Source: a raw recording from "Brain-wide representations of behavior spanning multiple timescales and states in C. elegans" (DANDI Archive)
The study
The authors image calcium in neurons across the head of freely crawling adult C. elegans while measuring locomotion and feeding with a separate camera. They ask how neurons represent behaviour, over which timescales, and how this depends on the animal's state.

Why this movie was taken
It is one of many recordings, not chosen for what it shows and possibly uneventful. Some animals, including this young adult (NeuroPAL strain SWF702), received one brief heat pulse halfway through about 16 min. Neuronal nuclei carry a green calcium indicator (GCaMP, brighter when calcium rises) and calcium-insensitive red proteins. Left: GCaMP as recorded, turning with the head. Top right: GCaMP centred and rotated to hold the head roughly still. Bottom right: red markers, aligned alike; changes shared with this panel are motion or focus. The clip covers 0 to 59.55 s, 100 frames about 0.6 s apart; an infrared laser warms the worm by about 10 C for 1 s at about 16 s, gone within 3 s. Each frame is a maximum projection over depth, lightly smoothed, with fixed contrast; pixels are 0.36 µm. Depth is lost, fast movement smears nuclei, bending and bleaching are uncorrected, neurons are not identified, and the picture may be mirrored.

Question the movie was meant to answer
Does GCaMP brightness in head nuclei change over time, around the heat pulse or otherwise, beyond changes shared with the red channel?

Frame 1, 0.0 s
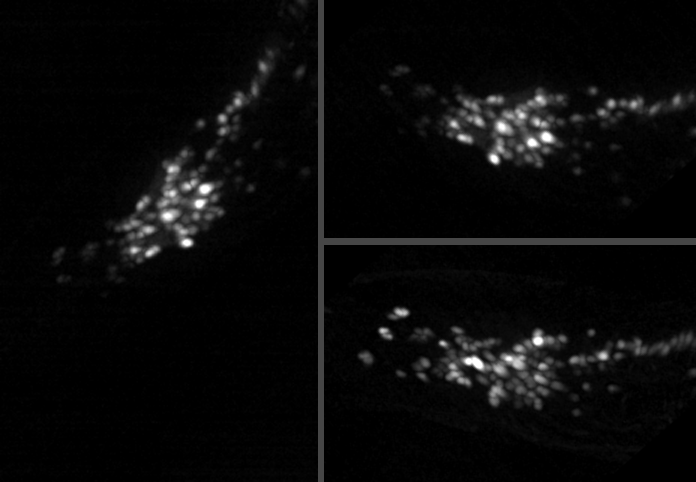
The head nervous system of this adult worm is at work before the heat pulse, with some neurons already much brighter in GCaMP than others. Nuclei are packed into the ganglia around the nerve ring, the main synaptic hub. A sparse group lies toward the nose, and a file trails backward, probably the retrovesicular ganglion and ventral nerve cord, which would put the ventral side along that edge. Sensory neurons feed interneurons, which drive head and body motor neurons. Depolarisation opens voltage-gated calcium channels, and nuclear GCaMP follows the resulting calcium over roughly seconds, too slowly to resolve individual electrical events.

Four or so nuclei in the middle and rear of the ganglia outshine their neighbours, including one at the margin opposite the cord, and they are not correspondingly prominent in the red markers. Several nuclei near the nose show the reverse, strong red but faint GCaMP. These mismatches could reflect calcium, but also unequal expression of either protein, so one frame cannot establish activity.

The pulse at about 16 s will test how heat enters this network. In other work, thermosensory and nociceptive neurons such as AFD and FLP respond to warming, and noxious heat commonly triggers reversal. This frame supplies the pre-stimulus reference.

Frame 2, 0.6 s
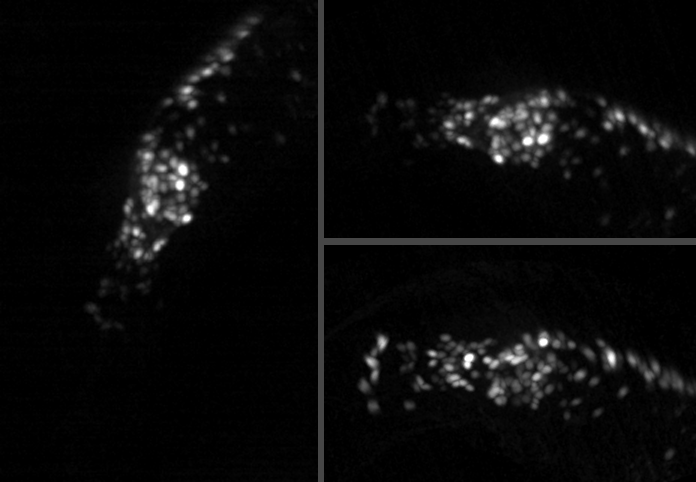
The worm bends its head away from the side carrying the probable ventral cord. The head swings through a large angle in 0.6 s, and the cord, nearly straight before, now arches along the outside of the curve. If that edge is ventral, this is a dorsal bend: dorsal head and neck muscles are probably shortening while ventral ones relax. In other work, cholinergic head motor neurons such as SMD and RMD help drive such alternating bends, with RME limiting their size. None can be identified here.

The bend also deforms the ganglia, so nuclei in both channels shift and separate more clearly. The two bright nuclei at the rear of the ganglion and the one at the margin opposite the cord stay bright in GCaMP, so their activity or expression difference outlasts the movement. The bright mid-ganglion nucleus looks somewhat dimmer, but changed overlap with neighbours could explain that, so this is not yet evidence of a calcium fall.

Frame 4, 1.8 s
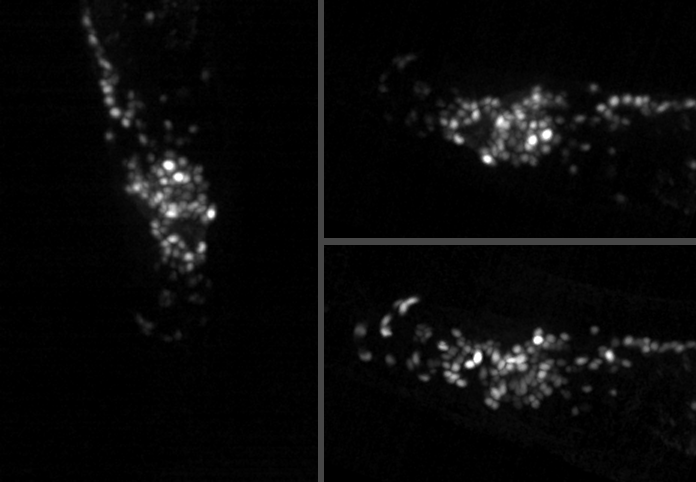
The worm carries its head about 40 degrees further to the probable dorsal side in the first 0.6 s, then stops and barely starts back by 1.8 s. While the head is still travelling that way, the neck unbends: the cord, arched at 0.6 s, straightens, and the nose tip curls toward the cord's side. If that edge is ventral, ventral muscle at the very front of the head is already shortening before the rest of the head and neck follow. In other work, opposing dorsal and ventral head motor neurons, with proprioceptive feedback, produce such alternation.

The two bright rear nuclei and the one opposite the cord keep their high GCaMP through both directions of bending. Their signal therefore does not visibly track this head swing, which fits either sustained calcium or high expression. The mid-ganglion nucleus is still almost as bright as at the start, too small a change to call a calcium fall. The nose nuclei stay faint in GCaMP despite strong red, so the curl brings no clear calcium rise there.

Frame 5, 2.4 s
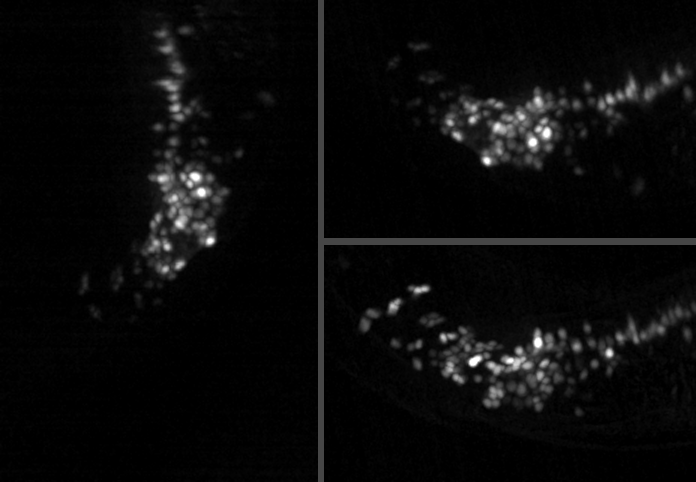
The probable ventral bend deepens and spreads from the nose tip into the neck, so the worm is now curved toward its cord along the whole visible region. The head swings about 30 degrees to that side and the cord, straight 0.6 s ago, lies along the inside of the curve. Its front nuclei crowd closer to the rear of the ganglion, as expected if ventral muscle is shortening there while dorsal muscle lengthens. This fits a bend that starts in the head and passes backward, as in forward crawling, though the head alone cannot show the direction of travel.

The two rear nuclei and the one opposite the cord remain bright in GCaMP through this second reversal of curvature. The mid-ganglion nucleus is now about 15% below its starting brightness while the red markers around it hold steady. Its neighbours have rearranged, so overlap may contribute, but a slow calcium decline is becoming possible. The cord nuclei are streaked in both channels, which reflects fast movement. No head-wide calcium change accompanies the bend.

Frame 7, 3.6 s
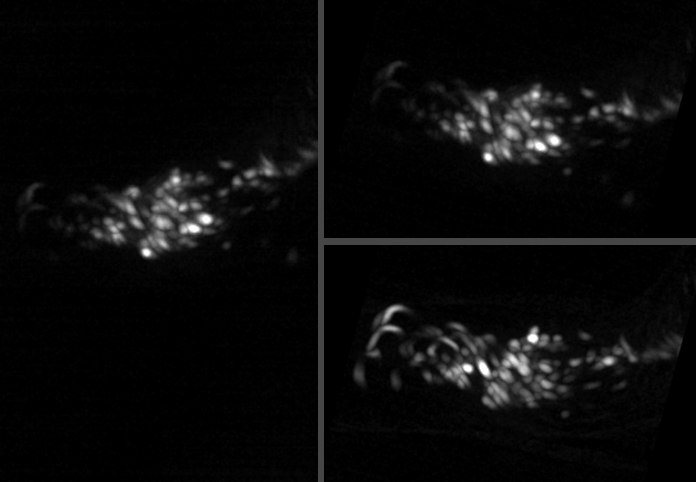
The worm carries its whole head and neck further round toward the probable ventral side, while the visible neck becomes straighter. The turn is modest in the first 0.6 s, then the head swings tens of degrees in the next 0.6 s. The cord turns with it and no longer curves so strongly beside the ganglion, so the strongest bend has probably passed into the body behind the visible region. That would suit a backward-travelling wave of ventral muscle shortening during forward crawling, but a sharp turn driven by the body could look the same, because the body is unseen.

The fast swing draws the nose nuclei into arcs and stretches ganglion nuclei in both channels, so their changed brightness cannot be read as calcium. The two rear nuclei and the one opposite the cord remain the strongest in GCaMP without matching red prominence. Their signal outlasts this larger swing as well, giving no sign that it follows head bending on this timescale.

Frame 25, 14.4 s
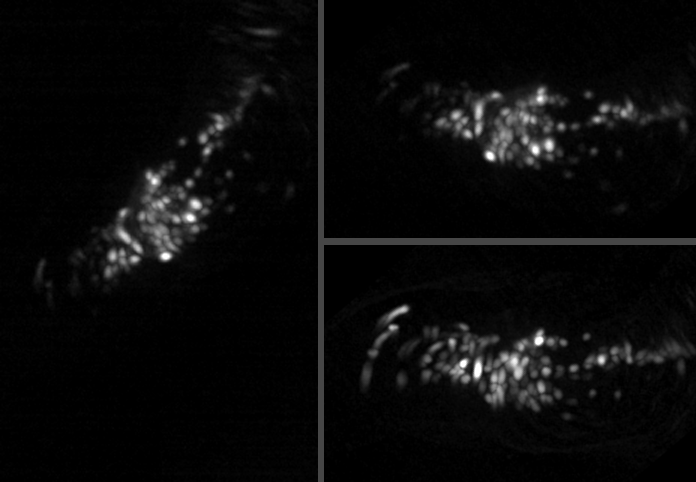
The worm keeps alternating its head between the two sides about every 3.5 s, as an active head motor circuit drives locomotor bends before heating; the behaviour camera logs forward crawling at roughly 0.1 mm/s throughout. The cord lies outside a probable dorsal bend from about 10.8 to 12.6 s, then becomes concave by 13.2 s as the head swings about 120 degrees toward the probable ventral side by 14.4 s, with opposing muscles probably trading contraction and relaxation.

The mid-ganglion nucleus has faded to little more than half its starting GCaMP by about 10 s and stays there, with no matching loss in the red markers nearby. This steady course is better explained by falling calcium than by overlap, as if the cell were relaxing from activation before the clip, though it cannot be followed in depth. The rear pair and the nucleus opposite the cord still stand out. All three sag together by about a fifth near 12 to 14 s and have largely recovered by 14.4 s, the rearmost least. The elongated signal in front of the main ganglion has a stretched counterpart in the red markers, pointing to motion. The network thus meets the coming heat pulse from a forward-crawling state, with these three cells high and the middle one low.

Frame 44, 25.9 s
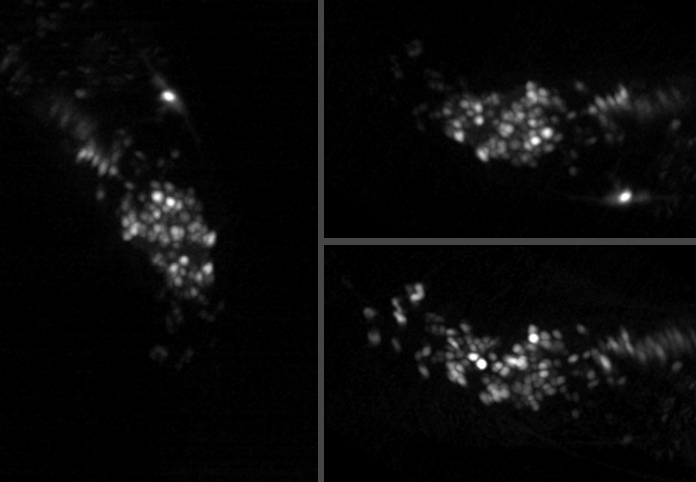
Heat is followed by a switch of neural and motor state. GCaMP drops across the head by about a fifth or more relative to the red markers at 16.8 to 17.4 s, probably in part because warming itself dims GCaMP, since it is abrupt and nearly all nuclei join in. The behaviour camera logs a reversal from 17.4 to 19.2 s, as noxious heat commonly evokes [PMC7100941]. As backing begins, the rear pair and the nucleus opposite the cord fall to roughly half, while the mid-ganglion nucleus rises by about 70% above its pre-heat level by 18.6 s; the red markers show no such exchange. A common heat artefact cannot make cells move in opposite directions. The three behave like forward-active cells such as AVB or RIB, and the middle one like reversal-active AVA, AIB or RIM [PMC8570696], though none is identified. The head barely swings from 18.0 to 20.5 s, then bends about 100 degrees to the probable ventral side by 21.7 s as the pair brightens again and forward crawling resumes. The middle nucleus stays high until about 25 s.

The three dip again briefly near 24.7 s, most in the nucleus opposite the cord. A spindle-shaped cell behind the ganglion, on the side opposite the cord, appears at 24.7 s in a probable dorsal bend and brightens further by 25.9 s, with almost no red. A calcium rise in body-wall muscle with off-target GCaMP is possible, but it comes too late to be a direct response to heat.

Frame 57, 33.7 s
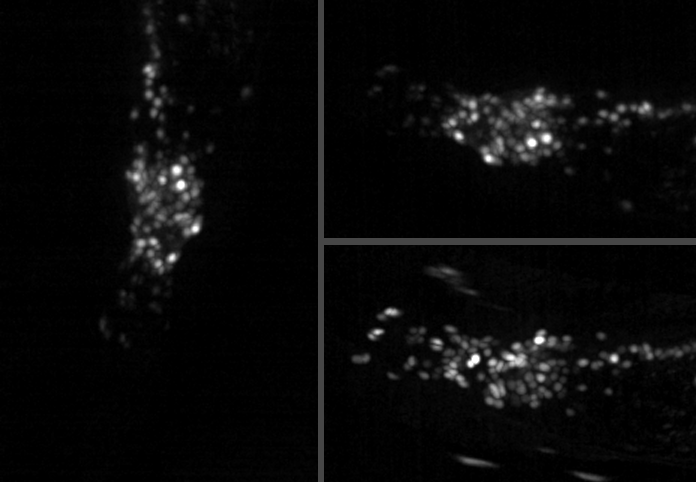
The muscle-like cell behind the ganglion has returned to low GCaMP, so its brightening was a transient rather than a lasting switch. It peaks at about 26 s, loses half its signal by 27.7 s and is faint by 30.1 s, sinking smoothly while a dim spot stays in the same place. That favours calcium being pumped back into stores and out of the cell over loss of the cell from view, though a focus shift is not excluded. A probable dorsal neck bend around 31.3 to 31.9 s, with the cord arching along its outside, does not relight the cell. This weakens the link to bending: contraction during such a bend does not reliably give this signal, and its identity stays open.

The worm crawls forward at about 0.1 mm/s, and its neurons settle back into the state seen before the heat. The rear pair stays bright, the nucleus opposite the cord climbs back over several seconds while its red signal stays flat, so its low spell near 25 s was probably a calcium dip, and the mid-ganglion nucleus fades to about a third of its post-heat peak. This slow decline after backing has ended is like that of AVA in other work [PMC8439659]. A nucleus in the front ganglion, on the side opposite the cord, brightens to roughly a third above its pre-heat level from about 28 s, with little change in red. A delayed effect of heat or ordinary activity could explain it.

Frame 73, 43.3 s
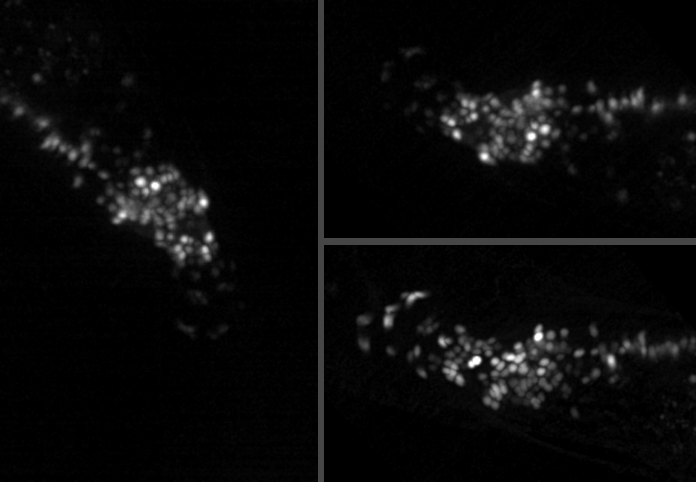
The head nervous system stays in its forward-crawling state about 27 s after heating, while the worm keeps bending its head. The rear pair and the nucleus opposite the cord still outshine their neighbours without matching prominence in the red markers, and the mid-ganglion nucleus stays low. Such persistence through many bends fits cells that follow travel state more than head position. The rearmost of the pair has been slightly weaker than its partner since about 40 s and is about 15% below its best by 43.3 s, possibly the start of a calcium fall in that cell. The front-ganglion nucleus also eases back near its pre-heat level from about 41 s.

The cord changes from concave to arched between about 40 and 41 s, then lies nearly straight by 43.3 s as the nose curls toward its side. Opposing head and neck muscles are therefore probably still alternating. The muscle-like cell stays faint through the arched phase, further weakening a simple link between its earlier transient and dorsal bending. Nose nuclei remain faint in GCaMP despite strong red, with no clear calcium response to the curl. No delayed, head-wide heat response is evident.

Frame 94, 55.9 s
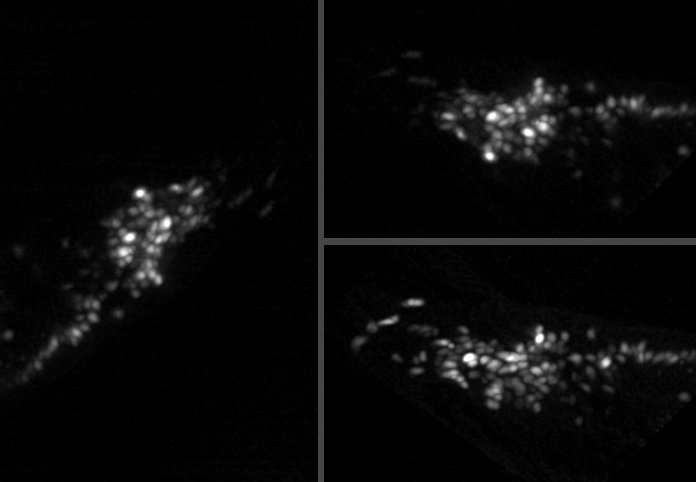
The same set of neurons switches state again as the worm backs up without a new stimulus. The behaviour camera logs a reversal from 45.1 to 51.7 s, about 29 s after the heat pulse, so it is probably spontaneous. The rear pair and the nucleus opposite the cord start down by 46.3 s and sink to between a quarter and a half of their earlier GCaMP by 50 s, while the front-middle nucleus climbs from 46.9 s and outshines everything from 50.5 s. The red markers show no matching sequence, though focus and overlap may contribute. This repeats the exchange seen after the heat, which makes a link to backward travel more likely than a direct effect of temperature. In other work, RIM tyramine inhibits forward-active AVB during reversals [PMC8570696], one way such opposition could arise. The head keeps swinging during this reversal, unlike the first.

As backing ends, the head swings about 130 degrees to the probable dorsal side between 51.7 and 54.1 s, and the animal then crawls off on a heading about 80 degrees from before. The three dimmed nuclei recover over about 2 s from 54.1 s, once forward crawling has resumed, and are bright by 55.9 s with the middle nucleus still high. Its persistence after backing ends suggests that its calcium decays slowly rather than mirroring the other cells moment by moment.

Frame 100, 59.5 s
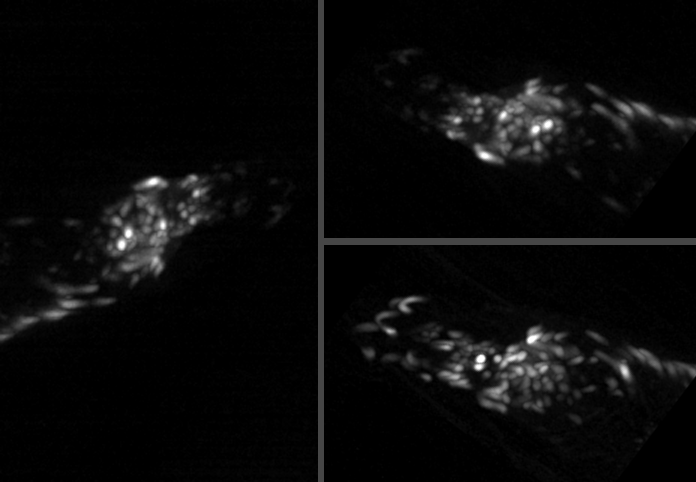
The worm crawls forward again and the three forward-state neurons complete their return. The rear member of the bright pair, still the weaker at 55.9 s, matches its partner by 57.1 s, and both hold high GCaMP to the end. The nucleus opposite the cord also stays bright. The front-middle nucleus, so dominant at 52.3 s, eases by only about a tenth and remains well above most neighbours, so both groups are bright for several seconds after the reversal. The red markers show no matching change, so calcium is the likelier reading, though overlap may contribute. Slow clearance of calcium from a cell that had been active in backing would explain this, as would continued activity during the turn; simple mutual inhibition at every instant would not.

The cord changes curvature several times, and nuclei streak lengthwise in both channels near 58.3 s, so the worm keeps moving without the pair dimming again. Head bending alone therefore does not explain their falls, whereas both logged reversals coincide with one. Over the minute, selected neurons probably changed calcium with travel direction, and no head-wide response to heat persisted.

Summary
Sensory neurons, interneurons and head motor neurons form a circuit around the nerve ring that steers the worm, and nuclear GCaMP reports their calcium over roughly seconds. From 0 to 16 s the worm crawled forward with alternating head bends, while a rear pair of nuclei and one opposite the cord stayed bright and a mid-ganglion nucleus faded. Just after the heat pulse, GCaMP dimmed across the head for a few seconds and the worm reversed, logged from 17.4 to 19.2 s. The three bright nuclei fell to about half and the mid-ganglion nucleus rose; the pair recovered by 21 to 23 s as forward crawling resumed. A muscle-like cell behind the ganglion brightened from 24.7 s and was faint by 30.1 s. The worm then crawled forward until a second reversal, logged from 45.1 to 51.7 s, when the three nuclei sank and the middle one rose again. After a deep probable dorsal turn they recovered by 55.9 to 57.1 s and stayed bright to the end, while the middle nucleus declined only slightly.

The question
Yes, in selected nuclei. The pair and the nucleus opposite the cord fell and the mid-ganglion nucleus rose in both reversals, without a matching red change; overlap and focus could contribute but would not be expected to repeat this way. Around the heat pulse, GCaMP also dropped relative to red across the head by about a fifth or more at 16.8 to 17.4 s and mostly recovered within several seconds. The two other heated worms examined dimmed at the same time and three unheated ones did not, so the dip follows the pulse. Warming probably lowers GCaMP fluorescence itself, so this need not be calcium. No head-wide response persisted beyond the drift seen in unheated worms. Brief responses in single sensory cells remain possible, because movement smeared nuclei and depth was lost.

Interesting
1. Three nuclei dimmed and another rose in two reversals, one just after heat and one without a stimulus. They may be forward- and reversal-active cells, like AVB or RIB against AVA, AIB or RIM [PMC8570696]. I am fairly confident of the link to reversals, and unsure of identity and mechanism. The middle nucleus stayed high for seconds after each reversal, as AVA does [PMC8439659], so the exchange is not a simple mirror. NeuroPAL identification and three-dimensional GCaMP-to-red traces would test it; silencing one group would test for inhibition.

2. A spindle-shaped cell behind the ganglion brightened briefly. It could be a body-wall muscle with off-target GCaMP, but a later similar bend did not relight it. Confidence in a calcium transient is moderate, and in muscle identity low. A muscle-specific marker and depth-resolved tracking would test both.

3. The two reversals ended differently. The one after heat led to a probable ventral swing and little lasting change in heading, whereas the second led to a deep probable dorsal swing and a new heading about 80 degrees away. Chance could explain this from one example each. A front-ganglion nucleus also rose about a third above its pre-heat level from about 28 to 40 s, a possible delayed effect of heat. Many heated and unheated worms would show whether either is reproducible.

